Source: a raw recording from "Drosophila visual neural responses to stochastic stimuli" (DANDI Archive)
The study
The authors alter ion channel expression in single neuron types of the fly's motion-detection circuit, and ask how the timing of excitatory and inhibitory inputs relates to the speed tuning of the direction-selective T4 (light edges) and T5 (dark edges) cells. Mi1 is one of the excitatory inputs to T4.

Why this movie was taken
It is one of many recordings of Mi1 activity during visual stimulation, from control flies and flies with altered channels in Mi1. This is a female control fly (Mi1_GC6f, no manipulation listed). Mi1 neurons in the optic lobe of the living fly carry GCaMP6f (brighter when calcium rises), imaged by two-photon microscopy at 930 nm. One grey fluorescence panel; scale not recorded. The clip is 780 of 11577 raw frames, averaged in fours: 195 frames, 0 to 59.69 s, about 0.31 s apart (assuming 13 Hz; the file's series header says 3 Hz, taken to be an error). Averaging and 1 px smoothing blur fast changes. Fixed contrast, gamma 0.9, enlarged 2x; may be rotated or mirrored. Stored frames appear already motion-corrected; 31 raw frames with large shifts were moved back, so black margins and jumps can be artefacts. Horizontal stripes or uniform flicker are probably stray stimulus light. What was shown to the fly during this clip is not stored. The clip was not chosen for its content and may be uneventful.

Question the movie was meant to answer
How does calcium in unmanipulated Mi1 neurons vary over time during a visual stimulus session, and where in the field?

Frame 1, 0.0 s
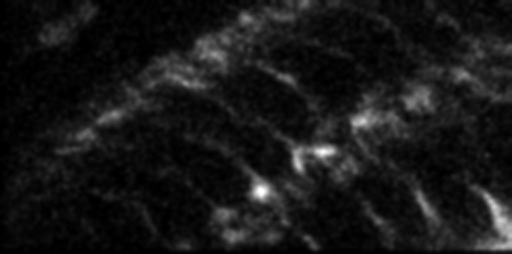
Mi1 neurons span the fly's medulla, normally one per column, so neighbouring cells sample neighbouring points in visual space. Each sends a neurite through the layers and arborises mainly in M1, M5 and M9/10. From other work, photoreceptors drive the lamina cell L1, whose glutamate inhibits Mi1. Brightening lowers L1 release, Mi1 depolarises and calcium enters, and its cholinergic terminals in M10 excite T4 dendrites. How quickly Mi1 rises and decays therefore helps set T4's speed tuning, which the study probes by altering Mi1's channels. This control fly gives the unmanipulated dynamics.

Here the Mi1 population shows that layered plan: an oblique band of arbors is joined by thin, roughly parallel neurites to a second, patchier row of arbors, and thicker processes continue beyond it toward a bright edge. These are probably successive arbor layers, but the frame alone does not say which is M1 or M10. A round varicosity and a forked branch in the middle row are brightest, while many neurites are faint. One frame cannot separate high calcium from more GCaMP6f or thicker neurite in the plane, so I take this only as a baseline. Active columns should reveal themselves by rising and falling against it.

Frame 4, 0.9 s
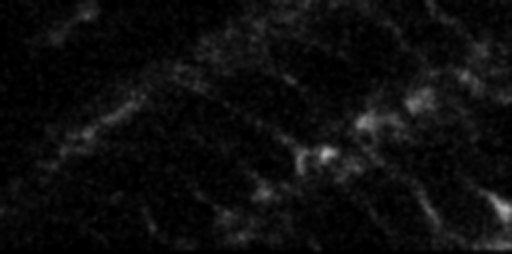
Mi1 fluorescence falls across most of the field within about a second, which would fit calcium being cleared after a shared depolarisation, though movement of the tissue through the focal plane may contribute. The fall is uneven: the round varicosity and much of the oblique arbor band lose about half of their brightness by 0.3 s and some 70% by 0.9 s, whereas the patches farther along the middle row hold until about 0.6 s and only then weaken. That staggering argues against a uniform change in stray light or bleaching.

If it is calcium, darkening in these columns is one possible cause: L1 would release more glutamate and close down Mi1 excitation, while pumps and exchangers remove calcium. The stimulus is unknown, so this is a guess. The thick curved process also changes shape between frames, too fast for growth, so the plane is probably shifting and loss of the varicosity from focus remains possible. A recovery in the same places would help to decide.

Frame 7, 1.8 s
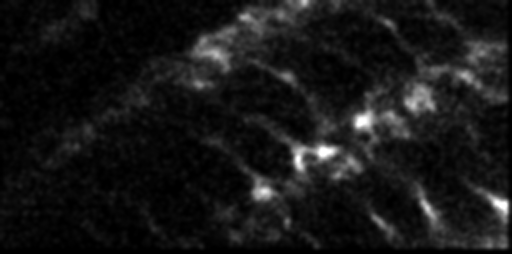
Many Mi1 neurons in the central columns now probably take up calcium together, reversing the earlier fall. The forked branch and compact varicosities of the middle row brighten from 1.2 s, most steeply by 1.5 s, while keeping nearly the same outlines, so calcium explains this better than new tissue entering the plane. The thin neurites and the nearby stretch of the oblique arbor band follow, with the band still rising at 1.8 s. Because arbors and connecting neurites brighten together, depolarisation probably spreads through whole cells; averaging and GCaMP6f kinetics prevent ranking layers by activation time.

The rise is not universal: the far end of the oblique band dims by about a fifth meanwhile, the near middle-row cluster gains little, and the separate patch beyond the band stays faint. Those columns may see a different part of the stimulus, but a slight tilt of the plane could also do this. Locally brightening stimulus, relieving L1's glutamatergic inhibition, is a plausible cause, though unrecorded here.

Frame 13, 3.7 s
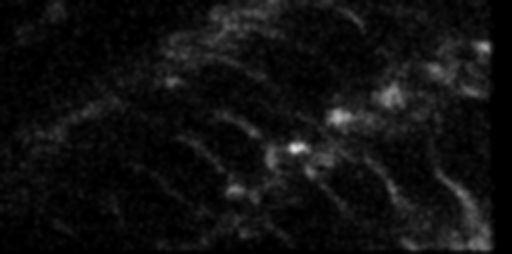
The Mi1 population in the central columns keeps its calcium raised for about another second before the brain moves and the calcium reading is lost. From 1.8 to 3.1 s the forked branch, the compact varicosities of the middle row and the nearby oblique arbor band stay brighter than at 0.9 s. They peak around 2.2 s, sag by 2.8 s, by about a fifth to a quarter in the middle row and by two fifths in the band, and mostly recover in part by 3.1 s. Such swings could be changes in drive or slight focus drift, but they show no travelling wave from column to column. The far band and near cluster stay faint throughout.

At 3.4 s neurites appear doubled and arbors smear, and by 3.7 s the whole array has shifted, with the thin neurites showing different stretches and the thick processes a new course. The fly has probably moved its brain, perhaps through head or proboscis muscles, carrying Mi1 cells through the focal plane. The dimming therefore need not mean hyperpolarisation or calcium clearance.

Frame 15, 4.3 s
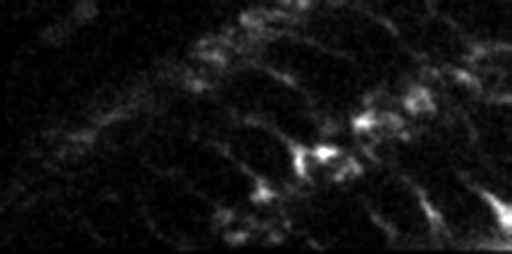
The Mi1 arbors mostly return to the imaged plane, so this recovery is better read as the brain settling than as a new calcium response. By 4.0 s the forked branch is recognisable again but still dim; by 4.3 s it, its neighbouring varicosities and the thick processes beyond them sharpen and brighten together. Neurite stretches and arbor patches along the nearer oblique band also come into view, and that change in what is sampled, not just in intensity, points to refocusing. A calcium rise could add to it, but cannot be separated here. The far end of the oblique band stays faint, perhaps because the plane is still tilted there.

Mi1 neurites run both ways from the middle row. Since Mi1 axons normally end in M9/10, this row is probably not that terminal layer; M5 or M1 fits better. The thick process flares at the edge of the field, perhaps into another arbor or toward a cell body.

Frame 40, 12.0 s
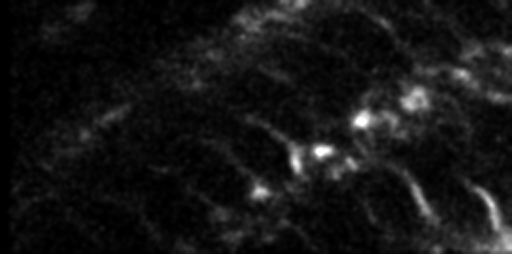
Mi1 columns on the near side (the far stretch of the oblique band, the near middle-row cluster and the neurites between them) probably hold raised calcium for about five seconds, while the central and farther columns follow a different course. By 5.5 s nearly all the arbors are brighter. The farther middle-row arbors then dim to a low at 8.3 s, with the compact varicosity losing over two thirds of its signal, yet the near side stays up until 10.2 s. It then falls by about half within 0.6 s, to a low at 10.8 s, as the farther row partly recovers. By 12.0 s the farther row is bright and the near side faint.

Arbors in both layers and their neurites change together, so column-wise drive fits, perhaps from stimulus reaching different points of visual space. Refocusing is a poor explanation, because the near side stays bright through 6 to 10 s although the outermost process changes its course early on and then settles.

The isolated patch beyond the band brightens about fourfold between 5.5 and 6.5 s, after the near arbors, and fades by 8.0 s. It may be a separate compartment of these cells with slower calcium.

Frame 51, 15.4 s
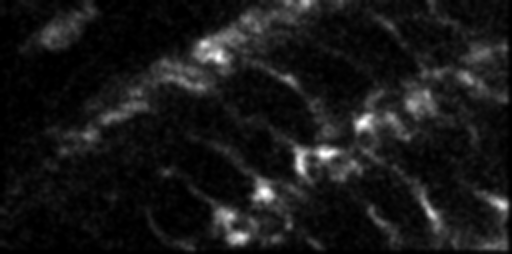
Mi1 neurons along the oblique band and in the near middle-row cluster probably take up calcium in two phases: slow and local, then fast and widespread. The thick process beyond the middle row changes shape by 12.6 s, so the plane has shifted and 12.0 s is a poor baseline. After that its profile stays fairly stable. The arbors in the band's central part strengthen from 13.2 s. Between 14.8 and 15.4 s the far band, the near cluster with its neurites and the isolated patch beyond the band all brighten, while the forked branch stays much the same and the farther middle-row arbors gain little.

This regional difference again suggests that column groups are driven separately, perhaps by local brightening that relieves L1 inhibition. It is not clean, though: part of the band changes from a loop to parallel strands at 15.4 s, so some focus change contributes. The sharp onset of the isolated patch could reflect either cause.

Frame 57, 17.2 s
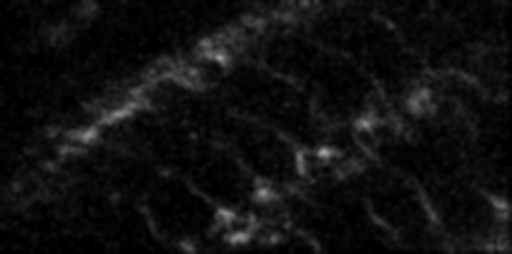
Mi1 neurons across most of the imaged columns probably lose calcium here, after a brief dip and rebound. The dip at 15.7 s dims most arbors by a fifth to two fifths, but the far band brightens through it and the thick processes keep their course, so a short regional calcium loss fits at least as well as a focus change; most arbors return by 16.0 to 16.3 s. From 16.3 s the forked branch, its varicosities, the central band and the farther middle row then fade together by about half over 0.9 s, keeping recognisable outlines. Withdrawal of excitation with calcium extrusion would fit, perhaps as local darkening restores L1 inhibition, but the stimulus is unknown.

The fade is not uniform: the far stretch of the band holds or strengthens at 16.9 to 17.2 s, which argues against bleaching or a loss of stray light. The near middle-row cluster, earlier its apparent partner, loses about a third by 16.9 s and has not recovered by 17.2 s, although it stays well above its level at 12.0 s. So the near side keeps more of its calcium than the central columns do, but its two arbor layers do not match exactly. Neurite stretches also change by 17.2 s, so a small plane shift may contribute.

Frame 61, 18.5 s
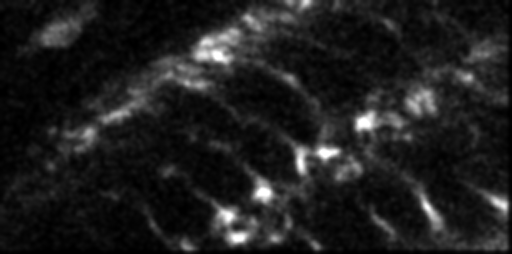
Mi1 neurons in the central columns, and along much of the middle row, probably take up calcium again in two steps, undoing the fade that ended at 17.2 s. The central oblique band, forked branch and compact varicosities partly recover by 17.5 s, ease slightly by 18.2 s, then brighten sharply by 18.5 s with mostly similar outlines. The far band and near cluster share both steps: each gains at 17.5 s and is brightest at 18.5 s. Renewed excitation reaching nearly all the imaged columns, perhaps from brightening that relieves L1 inhibition, would fit. The curved neurite between band and middle row becomes more continuous and ring-like arbors sharpen, so a little refocusing may add to it, though the thick processes keep their course.

The isolated patch beyond the band more than doubles by 18.5 s and is now a smooth oval, plausibly a Mi1 cell body. Since Mi1 somata normally lie outside the distal medulla, this would make the band M1 and the middle row M5, with the thick processes heading for M9/10; that remains an inference.

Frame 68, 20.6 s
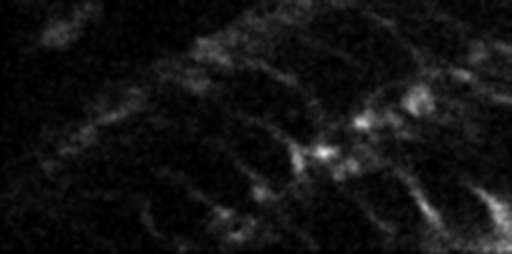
Mi1 neurons in most of the imaged columns probably go through another shared cycle of calcium loss, uptake and loss, after which the near side drops sharply. The oblique band and both parts of the middle row weaken by 19.1 s, recover at 19.7 to 20.0 s and weaken again by 20.3 s, largely keeping their outlines. Excitation reaching many columns at once would explain this, for example widespread brightening and darkening that alternately relieve and restore L1 inhibition.

The probable cell body reaches its peak at 18.8 s, brightening by about two fifths just as the arbors dim, and then declines slowly past their recovery at 19.7 s. That argues against a uniform light change and suggests that somatic calcium follows the arbors late and smooths their changes.

Between 20.0 and 20.6 s the near cluster loses about 60% and the far band over half, while the round arbor in the farther middle row persists. The near side has now been raised for about five seconds, from 15.1 to 20.3 s, much as it was from 5.5 to 10.2 s, so a repeating drive to these columns is possible. The outermost thick process fans out and the soma blurs at 20.6 s, so plane movement may exaggerate this last loss.

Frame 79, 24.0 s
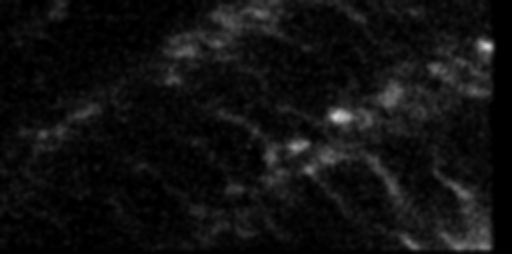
Mi1 neurons in the central columns and farther middle row probably take up calcium again and hold it for about two seconds with one brief dip, until brain movement interrupts the reading. The compact varicosity and round arbor of the farther middle row brighten first, by 21.2 s, while the oblique band fades and blurs. By 21.5 to 21.8 s the forked branch, central band and connecting neurites are bright too. This order need not mean that one layer leads, because the outermost thick process narrows between those moments and the plane has evidently shifted. All lose about a quarter to a third at 22.5 s and recover by 22.8 s. By 23.4 s the outermost process fans out again, much as at 20.6 s, yet the arbors stay far brighter, so focus alone is an unlikely explanation. Sustained relief from L1 inhibition would fit, with the stimulus unknown.

The near cluster and far band stay low throughout, so these columns are driven separately from the central ones. The probable soma stays faint too, as expected if it belongs to the inactive columns.

At 24.0 s the whole array is displaced and neurite profiles change, so this dimming cannot be read as calcium clearance.

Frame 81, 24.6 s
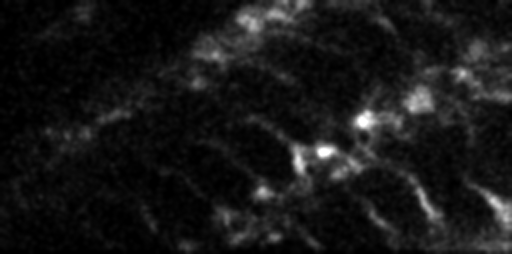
The Mi1 array returns to the imaged plane as the brain settles, so most of this brightening is probably refocusing rather than a new calcium response. At 24.3 s the arbors are still dim and blurred, and parts of the oblique band are even fainter. By 24.6 s the forked branch, the central band, the connecting neurites and the thick processes sharpen together. A small ring of neurite also appears beside the brightest varicosity, a change in which tissue is sampled. This supports reading the dimming at 24.0 s as movement, not calcium clearance.

The two compact varicosities of the middle row remain among the brightest structures throughout and end very bright. Calcium in those columns may therefore have stayed raised through the movement, although dense GCaMP6f or a thick varicosity would also stand out. The near cluster gains modestly and the far band stays faint, so the earlier regional difference persists, whether through weaker drive or a tilted plane.

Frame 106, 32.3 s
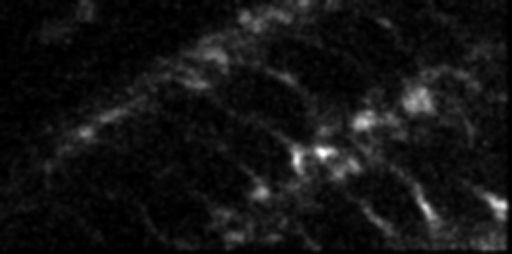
Mi1 neurons on the near side, along the far oblique band and in the near middle-row cluster, probably take up calcium for a third time and hold it for about five seconds, then lose it while the farther middle row strengthens. The central band is bright by 24.9 s; by 25.8 s the far band, the cluster and the neurites between them have brightened together, which again fits whole-cell depolarisation. The cluster dips by a third at 28.0 s while the far band stays fully bright, so the arbor layers do not track each other exactly. Both are still raised at 29.8 s. Between 30.2 and 30.5 s cluster and band each lose about a third, whereas the farther row's compact varicosity doubles and the round arbor gains half.

Opposite changes in separate column groups within one frame fit local visual drive better than refocusing; the thick processes shift only briefly, near 29 s, while the near side stays bright through it. This raised phase starts and ends about ten seconds after the one from 15.1 to 20.3 s, so these columns are probably paced by a repeating stimulus. Local brightening relieving L1 inhibition is a plausible cause, though the stimulus is unknown.

From 30.5 to 32.3 s the near side stays low and the central and farther arbors vary from frame to frame.

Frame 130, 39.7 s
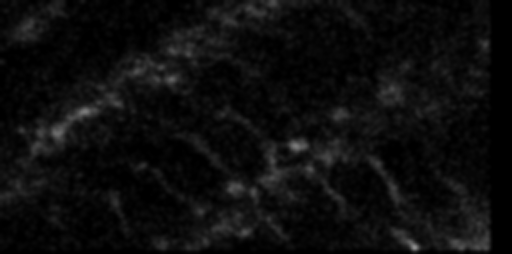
Mi1 neurons on the near side probably take up calcium for a fourth time, while the central and farther columns lose theirs in stages, until brain movement ends the reading. At 33.5 s the central oblique band, forked branch and farther middle row are bright, while the far band and near cluster are faint. The far band and near cluster rise together by about 40% between 35.1 and 35.4 s, some ten seconds after their previous rise. By 36.0 s the fork and farther row have lost about half of their signal, yet the near side has kept its gain. At 37.2 s nearly all these arbors, with their neurites and thick processes, are bright together. By 38.5 s the central band and farther row fade again, while the far band and near cluster hold more of theirs.

Outlines stay similar from 34.8 to 38.5 s, so calcium explains these swings better than refocusing. The even spacing of the near-side rises makes a repeating stimulus to those columns the likely source, and a widespread excitation at 37.2 s would add to it; relief from L1 inhibition is one plausible route, with the stimulus unknown.

From 39.4 s, and clearly at 39.7 s, the array is displaced and different neurite stretches appear, so the general dimming cannot be read as calcium clearance.

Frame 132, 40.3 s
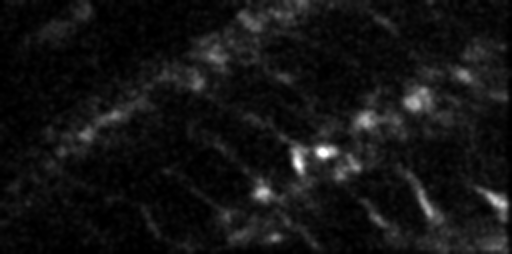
The Mi1 array comes back into the imaged plane as the brain settles, and calcium in the middle-row columns may have risen meanwhile. At 40.0 s nearly all the arbors are still fainter and smeared, consistent with continued movement. By 40.3 s the forked branch, compact varicosities, farther middle-row arbors and thick processes sharpen and brighten sharply together, which within 0.3 s points largely to refocusing.

Refocusing may not be the whole story. The farther row had already faded by 38.5 s, before the displacement, yet now returns bright, so renewed excitation could have arrived during the movement. A slightly different final plane could do the same. The far oblique band, least dimmed at 40.0 s, barely gains, so those columns are either more weakly driven or still tilted from focus.

Bright middle-row varicosities also followed the 24.0 s movement; whether arousal or visual drive contributes is only a guess.

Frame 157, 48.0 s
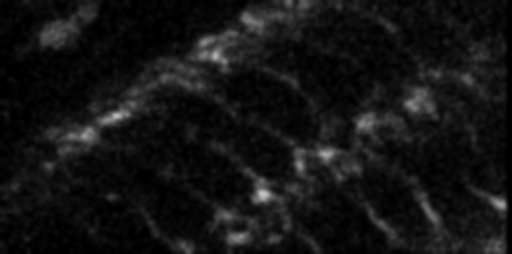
Mi1 neurons in the central columns and farther middle row probably go through two calcium rises, after which the near side switches on. The forked branch, compact varicosities, central oblique band and thick processes are brighter at 41.5 s and dim at 42.8 s; the middle row is bright again from 43.1 s and the band from 44.3 s. Their outlines barely change, so calcium uptake, clearance and renewed uptake fit better than refocusing. This also supports real excitation contributing to the brightness at 40.3 s.

At 44.3 s the near cluster and far band remain weak. By 45.5 s the central and farther arbors have faded, and by 45.8 s the far band and near cluster have jumped by over a third within one frame. That side stays strong to 48.0 s while the central arbors recover only in part. This is the fifth such rise, again about ten seconds after the last, so it fits a repeating stimulus reaching these columns, perhaps brightening that relieves L1 inhibition, though the stimulus is unknown.

The probable soma, faint at 44.3 s, climbs after the near-side arbors, peaks near 47.7 s and is still clear at 48.0 s. It probably belongs to these columns and reports their calcium slowly; the thick processes hold their course, so refocusing is a weaker explanation.

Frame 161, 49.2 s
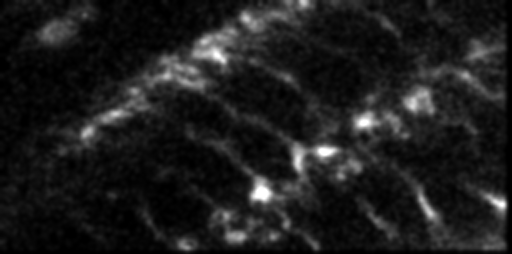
Mi1 neurons in the central columns and farther middle row probably take up calcium together again, while the near side stays raised, so for a moment nearly the whole imaged array is active. From 48.0 s the arbors first recover unevenly, with the forked branch, compact varicosities and near varicosity gaining about 30 to 50% by 48.6 to 48.9 s. Within the next 0.3 s these, the central oblique band, the round arbor and the connecting neurites all brighten sharply. GCaMP6f can rise that fast, and the varicosities keep similar positions and outlines, so shared excitation fits, perhaps widespread brightening that relieves L1 inhibition.

The size of the jump differs between columns: about half again or more in the forked branch, round arbor and compact varicosity, but only a quarter in the near cluster and almost nothing in the far band, which was already bright. The probable soma gains slightly. This argues against uniform stray light. The thick processes also brighten but keep their course, so refocusing can add only a little. With arbors and neurites brightening in the same frame, no layer can be said to lead.

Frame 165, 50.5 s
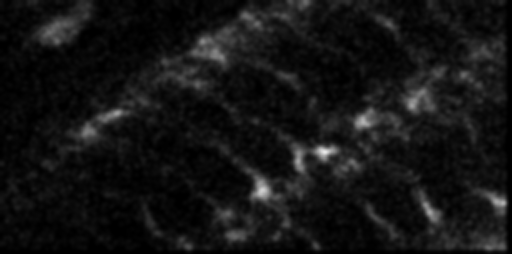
Mi1 neurons across most of the imaged columns probably lose calcium by the end of this interval, after a brief dip and rebound. Arbors in both layers and their neurites dim at 49.5 s, recover fully at 49.8 s, ease slightly by 50.2 s and then lose about a third to a half by 50.5 s. The central oblique band, the near cluster and the farther row lose most, with their main arbors still recognisable in place. Withdrawal of shared excitation, perhaps by darkening that restores L1 inhibition, would fit, with the stimulus unknown. For the near side, this fall comes about five seconds after its rise at 45.8 s, matching the length of its earlier raised phases.

The probable soma holds its brightness through the first dip, is brightest at 50.2 s and loses only about a quarter by 50.5 s, so it again lags and smooths the arbors; a short stretch of the far band also stays fairly bright. Neither bleaching nor uniform stray light therefore explains the loss. The one-frame dip is less secure: it is fast even for GCaMP6f, and a small focus shift could produce it, although the thick processes keep their course.

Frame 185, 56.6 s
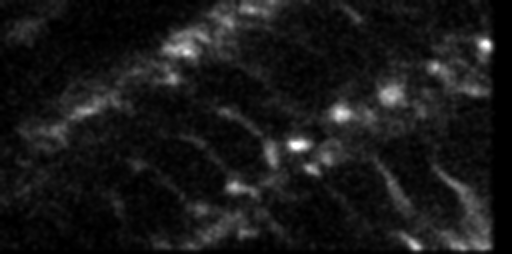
Mi1 neurons in the central columns and farther middle row probably take up calcium again while the near side is low, before the near side rises for a sixth time and the brain moves twice. Most arbors are dim at 51.4 s and dimmest near 52.0 s. By 52.6 s the forked branch, compact varicosities and round arbor are bright in nearly unchanged outline, while the far band stays weak, which fits renewed local excitation. Much of this persists at 53.5 s, although the near cluster stays faint.

At 54.2 to 54.5 s the array is displaced and smeared. It is back by 55.1 s, and the far band and near cluster then climb until 56.0 s while the farther row weakens. The near side thus rises about ten seconds after its last rise, even though movement has intervened.

At 56.3 s the arbors smear and dim together, so the brain moves again, and by 56.6 s it is displaced into a pose much like that at 54.5 s, with similar long, curved thick processes. Yet the arbors are far brighter than at 54.5 s. Higher calcium, especially on the near side, less motion blur or a slightly different plane could explain that. Displacement alone therefore need not dim Mi1, so earlier displaced dimming may have included motion blur or real calcium loss.

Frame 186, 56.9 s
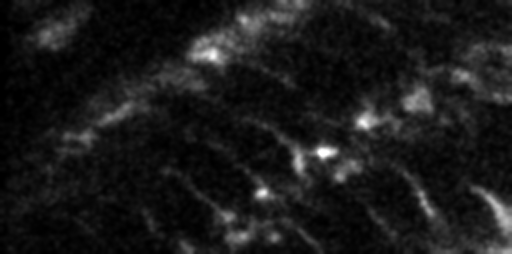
The Mi1 array settles back from its displaced pose to its usual place, and calcium in the central columns and farther middle row probably stays raised through it. The bright varicosity beside the forked branch remains the brightest structure, and the compact varicosity, round arbor and central oblique band also stay bright. That persistence favours real excitation behind the bright arbors at 56.6 s, though dense GCaMP6f or thick neurite would also stand out.

The smaller differences look like a new focal plane rather than new calcium. The neurite leading to the forked branch becomes more continuous, the small ring beside the varicosity breaks into lobes, the thick processes sharpen, and the probable soma doubles in brightness while nearby parts of the band change unevenly. Such rapid changes in profile cannot be growth, and no column group clearly gains or loses drive. The soma's rise could partly be its slow calcium following the near-side arbors, which were already active.

The changed course of the thick processes shows that the displacement was real tissue movement, although alignment may have altered its apparent distance.

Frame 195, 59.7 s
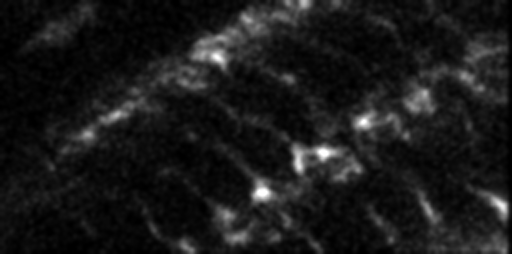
Mi1 neurons in the central columns and farther middle row probably go through one more cycle of calcium loss and uptake, while the near side stays raised. The arbors first sharpen by 57.2 s, mostly refocusing. The central oblique band, compact varicosities and round arbor then fade over about 1.3 s, by a third to a half in most, stay low at 58.8 s, and brighten abruptly by 59.1 s, remaining bright at 59.7 s. The forked branch and the band's main arbor largely keep their outlines, so calcium fits better than focus alone. Withdrawn and then renewed excitation, perhaps through L1 inhibition returning and lifting, would explain it, with the stimulus unknown. A slow fall and quick rise also suit GCaMP6f, whose decay is slower than its onset.

The far band loses only about a tenth, and the near cluster about a quarter with a small recovery, so the near columns remain active as the clip ends. The probable soma dims with the arbors but stays dim as they brighten, which argues against uniform light and fits its slow response. Thin neurites still change continuity, so small plane shifts persist.

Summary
Mi1 neurons carry light-increment signals through the medulla. From other work, brightening reduces glutamate release from L1, Mi1 depolarises and calcium enters, and Mi1 excites T4 in M10; GABAergic inhibition also shapes this response, so L1 is not the only route (PMC6845231). Here arbors in an oblique band connect by neurites to a middle row, probably M1 and M5.

Calcium probably followed two different courses in neighbouring columns. On the near side (far band, near cluster and their neurites) fluorescence was raised for about five seconds and low for about five, six times: 5.5 to 10.2, 15.1 to 20.3, 25.5 to 30.2, 35.4 to 39.1, 45.8 to 50.2 s and from about 55.5 s to the end. The central and farther columns rose and fell irregularly, over fractions of a second to several seconds, without that rhythm. Some fast rises and falls were shared by nearly all columns, as at 18.5, 37.2 and 49.2 s. Displacement interrupted the reading near 3.7, 24.0, 39.7, 54.5 and 56.6 s. By 59.7 s the arbors closely resemble those at 0.0 s, so lasting bleaching or loss of tissue was slight.

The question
Largely answered for when and where, not for why. Near-side arbors roughly doubled in each raised phase, with onsets 9.6 to 10.4 s apart. Arbors in both layers and their joining neurites shared the cycle, whereas the forked branch, the neurite next to it, and the farther row did not. Their outlines hardly differed between raised and low phases, and the thick processes' course did not follow the cycle, so tilt or refocusing is an unlikely main cause. Such regular pacing suggests a repeating stimulus seen only by some columns; a cycle of about ten seconds also appears in another control fly. Without the stimulus record no rise can be called a light response. Averaging prevents measuring response kinetics or layer order, so the movie says little about T4 speed tuning.

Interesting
First, a boundary between paced and unpaced columns runs between the near varicosity and the forked branch. It could mark the edge of the screen or of a stimulus patch in visual space, or differing adaptation. I am confident of the rhythm, less of its cause. Aligning to the stimulus log and repeating in darkness would separate a driven from an internal rhythm.

Second, the probable soma brightened in the near-side raised phases, but it climbed for about a second after the arbors' rise and faded more slowly. Slow calcium entry or diffusion in the cell body of a near-side Mi1 would fit. Confidence is moderate, because its cell is not traced. Sparse labelling with a calcium-insensitive red marker would test it.

Third, band and middle-row arbors on the near side sometimes diverged, as at 16.9 to 17.2 s and 28.0 s. Calcium may be regulated locally within Mi1, but the arbors may belong to different cells. Confidence is low. Simultaneous imaging of several layers in one cell would test it.

